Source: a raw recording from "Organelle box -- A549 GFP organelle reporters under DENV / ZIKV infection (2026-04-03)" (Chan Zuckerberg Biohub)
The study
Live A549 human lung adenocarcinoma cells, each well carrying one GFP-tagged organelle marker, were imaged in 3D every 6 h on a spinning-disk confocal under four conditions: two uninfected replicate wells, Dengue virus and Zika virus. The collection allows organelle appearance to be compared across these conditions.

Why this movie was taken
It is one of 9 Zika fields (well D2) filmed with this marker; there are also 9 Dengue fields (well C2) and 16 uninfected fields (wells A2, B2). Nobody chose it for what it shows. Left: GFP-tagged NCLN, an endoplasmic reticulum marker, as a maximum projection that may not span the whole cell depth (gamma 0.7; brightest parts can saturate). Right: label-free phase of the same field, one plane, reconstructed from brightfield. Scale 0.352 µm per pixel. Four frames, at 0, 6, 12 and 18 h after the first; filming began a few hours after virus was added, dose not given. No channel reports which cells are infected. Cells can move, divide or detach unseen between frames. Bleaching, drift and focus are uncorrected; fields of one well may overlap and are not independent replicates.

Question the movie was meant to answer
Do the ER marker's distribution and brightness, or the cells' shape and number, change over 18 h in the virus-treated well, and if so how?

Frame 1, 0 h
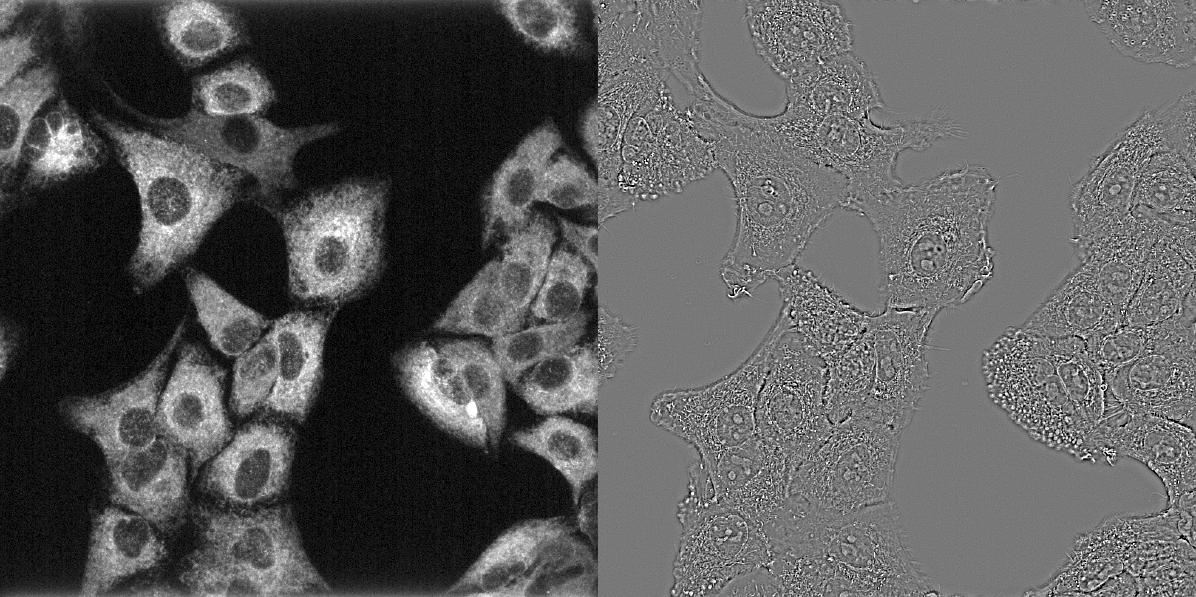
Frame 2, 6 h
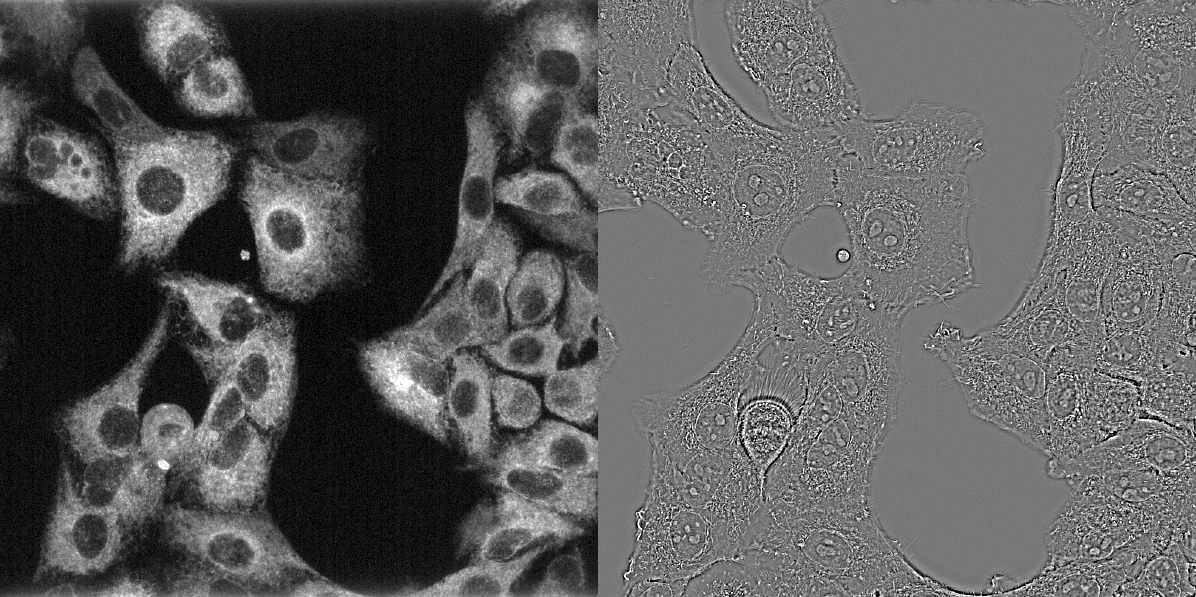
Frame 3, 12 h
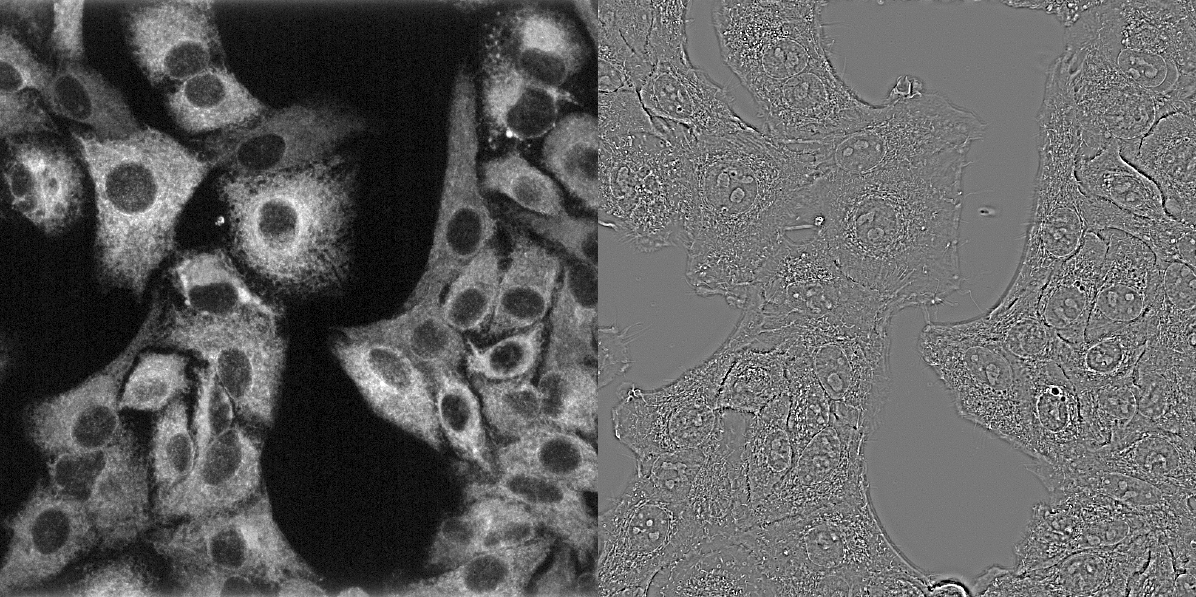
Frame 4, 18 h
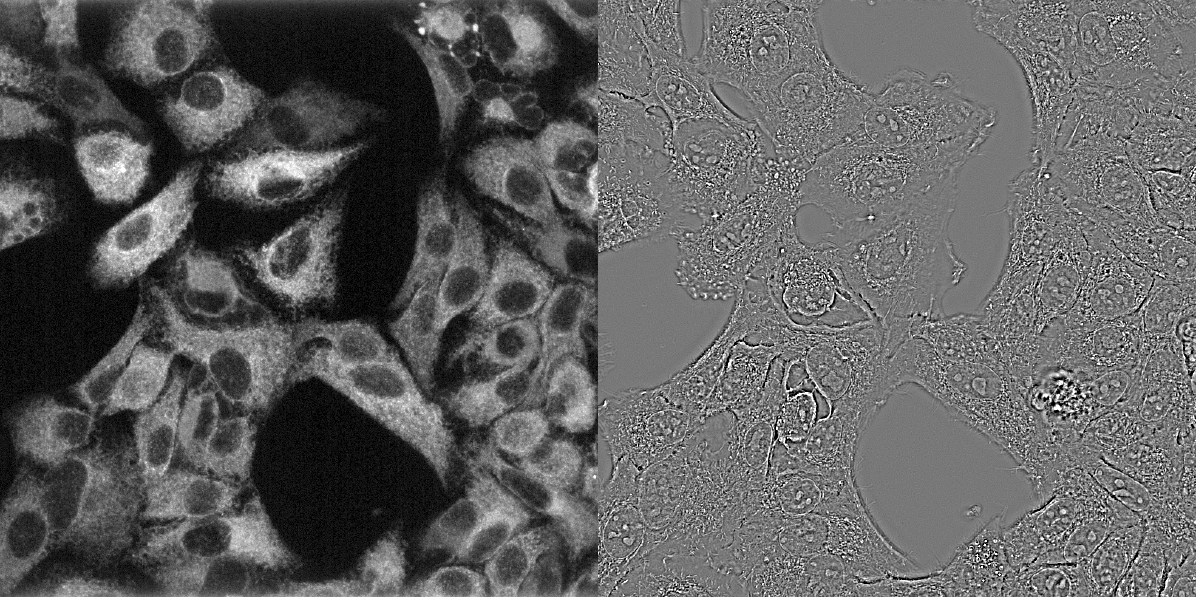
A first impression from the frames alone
ER gathers into smooth juxtanuclear masses while the periphery loses its mesh. Seen: loose NCLN gatherings at 6 h (about 70-90 µm²) become denser, smoother masses at 12 h (about 115-135 µm²), and masses persist at 18 h while the surrounding cytoplasm keeps little mesh. Known: flaviviruses can draw ER into a perinuclear compartment, and an earlier note cites 50-300 µm² in other work. Inference: growth together with peripheral depletion suggests the existing ER is moved rather than only thickened. Cause is unresolved, because an uninfected field also held several juxtanuclear masses by 18 h and infected cells are unmarked.

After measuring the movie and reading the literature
Cell membrane network balls up beside the nucleus
In two lung cells of a Zika-treated well, the endoplasmic reticulum is gathered in a lump beside the nucleus whose border sharpens over 6 hours, as Zika-type viruses are known to cause, but three lumps measuring much the same were found in one of two uninfected fields, so the virus is not shown to be the cause.

What speaks against the viral reading comes first. Three separate juxtanuclear ER masses lie in one of two uninfected fields at 18 h. Measured in the same way, their brightness, border steepness and peripheral dimness fall inside the range of the masses in virus-treated fields. Shape alone cannot identify infection, and no viral marker exists here.

What is seen in the main movie is real but narrower than the first reader wrote. Two neighbouring cells at the top of the right-hand island hold a bright NCLN mass beside the nucleus at 6, 12 and 18 h. In both, the border becomes about twice as steep from 6 to 12 h. Growth depends on the threshold: both masses grow from 6 to 12 h when each is measured against its own peak (97 to 142 and 80 to 128 µm²), one of two grows at a fixed level, and the upper shrinks at a lower level. The lower mass dims relative to the field and is much smaller by 18 h. Texture inside does not become smoother. Peripheral dimming is clear round the upper mass and slight round the lower from 6 to 12 h.

Redistribution of existing ER is plausible, since 52-57% of the pair's signal sits in the masses, but it is untested. The outline is hand-drawn, its area changes, and a maximum projection of unknown depth can make a thick juxtanuclear zone bright. Projection is unlikely to explain the sharpening, because whole-field sharpness did not rise. Phase shows the region packed with granules, so other organelles gather too. Cell identity across 6 h gaps is inferred.

Masses were scored in 4 of 4 virus-treated fields (2, 3, 5 and 7) and in 1 of 2 uninfected fields (0 and 3) at 18 h. The scoring was not blind, tile selection was uneven, and there is one well per virus, so no rate difference is claimed.

The known flavivirus response fits well. Zika-infected HeLa cells concentrate about half of their ER beside the nucleus while the periphery thins, and infected A549 cells form one-sided replication clusters. I give this about 50% for these two cells and non-viral gathering about 33%. The nearest paper, PMC10754076, already shows the phenomenon live; only the marker and cell line differ. The record reports nothing on it. The test that would decide is dsRNA or NS3 staining in the same cells, including those of well B2.

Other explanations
1. Non-viral juxtanuclear ER gathering (centrosomal, crowding, stress): about 33%. For: the 3 uninfected masses, indistinguishable in a check. Against: 0 of 2 uninfected fields lack crowding at 18 h, yet uninfected1_6 has no scored mass, so crowding alone is not enough.
2. Cell damage or dying cells: about 10%, may coexist with infection. For: bright dots at 12-18 h, rimmed compartments at 18 h, shrinking lower mass. Against: the upper cell keeps a nucleus with nucleoli in phase.
3. Local thickness, focus or projection: about 7%. A maximum projection of unknown depth can brighten a thick juxtanuclear zone and cannot give total ER, so it could produce part of the apparent concentration. Against it as the whole cause: border slope doubles while whole-field sharpness does not rise (0.135, 0.131, 0.130).
Virus carry-over into well B2 would explain the uninfected masses but has no evidence.

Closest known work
Nearest: PMC10754076 (opened, passages and a long section). Live Zika-infected HeLa: ER clusters grow, merge and converge beside the nucleus, periphery becomes sparse, 50.9% of ER in the compartment; Dengue the same. Differs in cell line, ER marker, viral staining and finer time steps.
PMC13288479 (opened, passages): A549; about 80% of Zika-infected cells have one-sided replication-vesicle clusters at 24 h; ER concentrates there in West Nile infection and is symmetric in mock. Same cell line; fixed cells.
PMC8699624 (opened, passages): Zika viroplasm marked by calnexin in SNB19, spherical or toroidal, centrosome at core.
PMC13517270 (opened, passages): NS3 alone makes a similar mass; thapsigargin did not overtly change ER form.
Not opened, abstracts only: PMC7708840, PMC11915877, PMC7505659 (NCLN in the translocon).
Left as new: only the NCLN marker in live A549 cells, and masses in a nominally uninfected field, whose cause is unknown.

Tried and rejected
Withdrawn: my claims that depletion is more extreme in virus fields and that masses are more common there beyond doubt. A check found uninfected masses matching, and the count in uninfected2_8 (3) is at or above main (2) and ZIKV_3 (3).
Whole-field bright blobs at 18 h (1.8x median): Zika 16, 13, 19, Dengue 18, uninfected 12, 5; includes ordinary bright cells, so not decisive. A 641-tile set could not be scored. The 144-tile set drew unevenly (18 h: ZIKV_5 32, DENV_2 19, main 13, ZIKV_3 13, uninfected 8 and 5), missed at least one main-field mass, and its single scorer had seen the sheets, so it was not blind. Cells were not counted, so no rate per cell. Smoothing tested and not found. Unscored 'possible' tiles at 18 h: main 5, ZIKV_3 1, ZIKV_5 8, DENV_2 1, uninfected 1 and 0.
One tile in uninfected1_6 at 0 h was also scored as a mass.

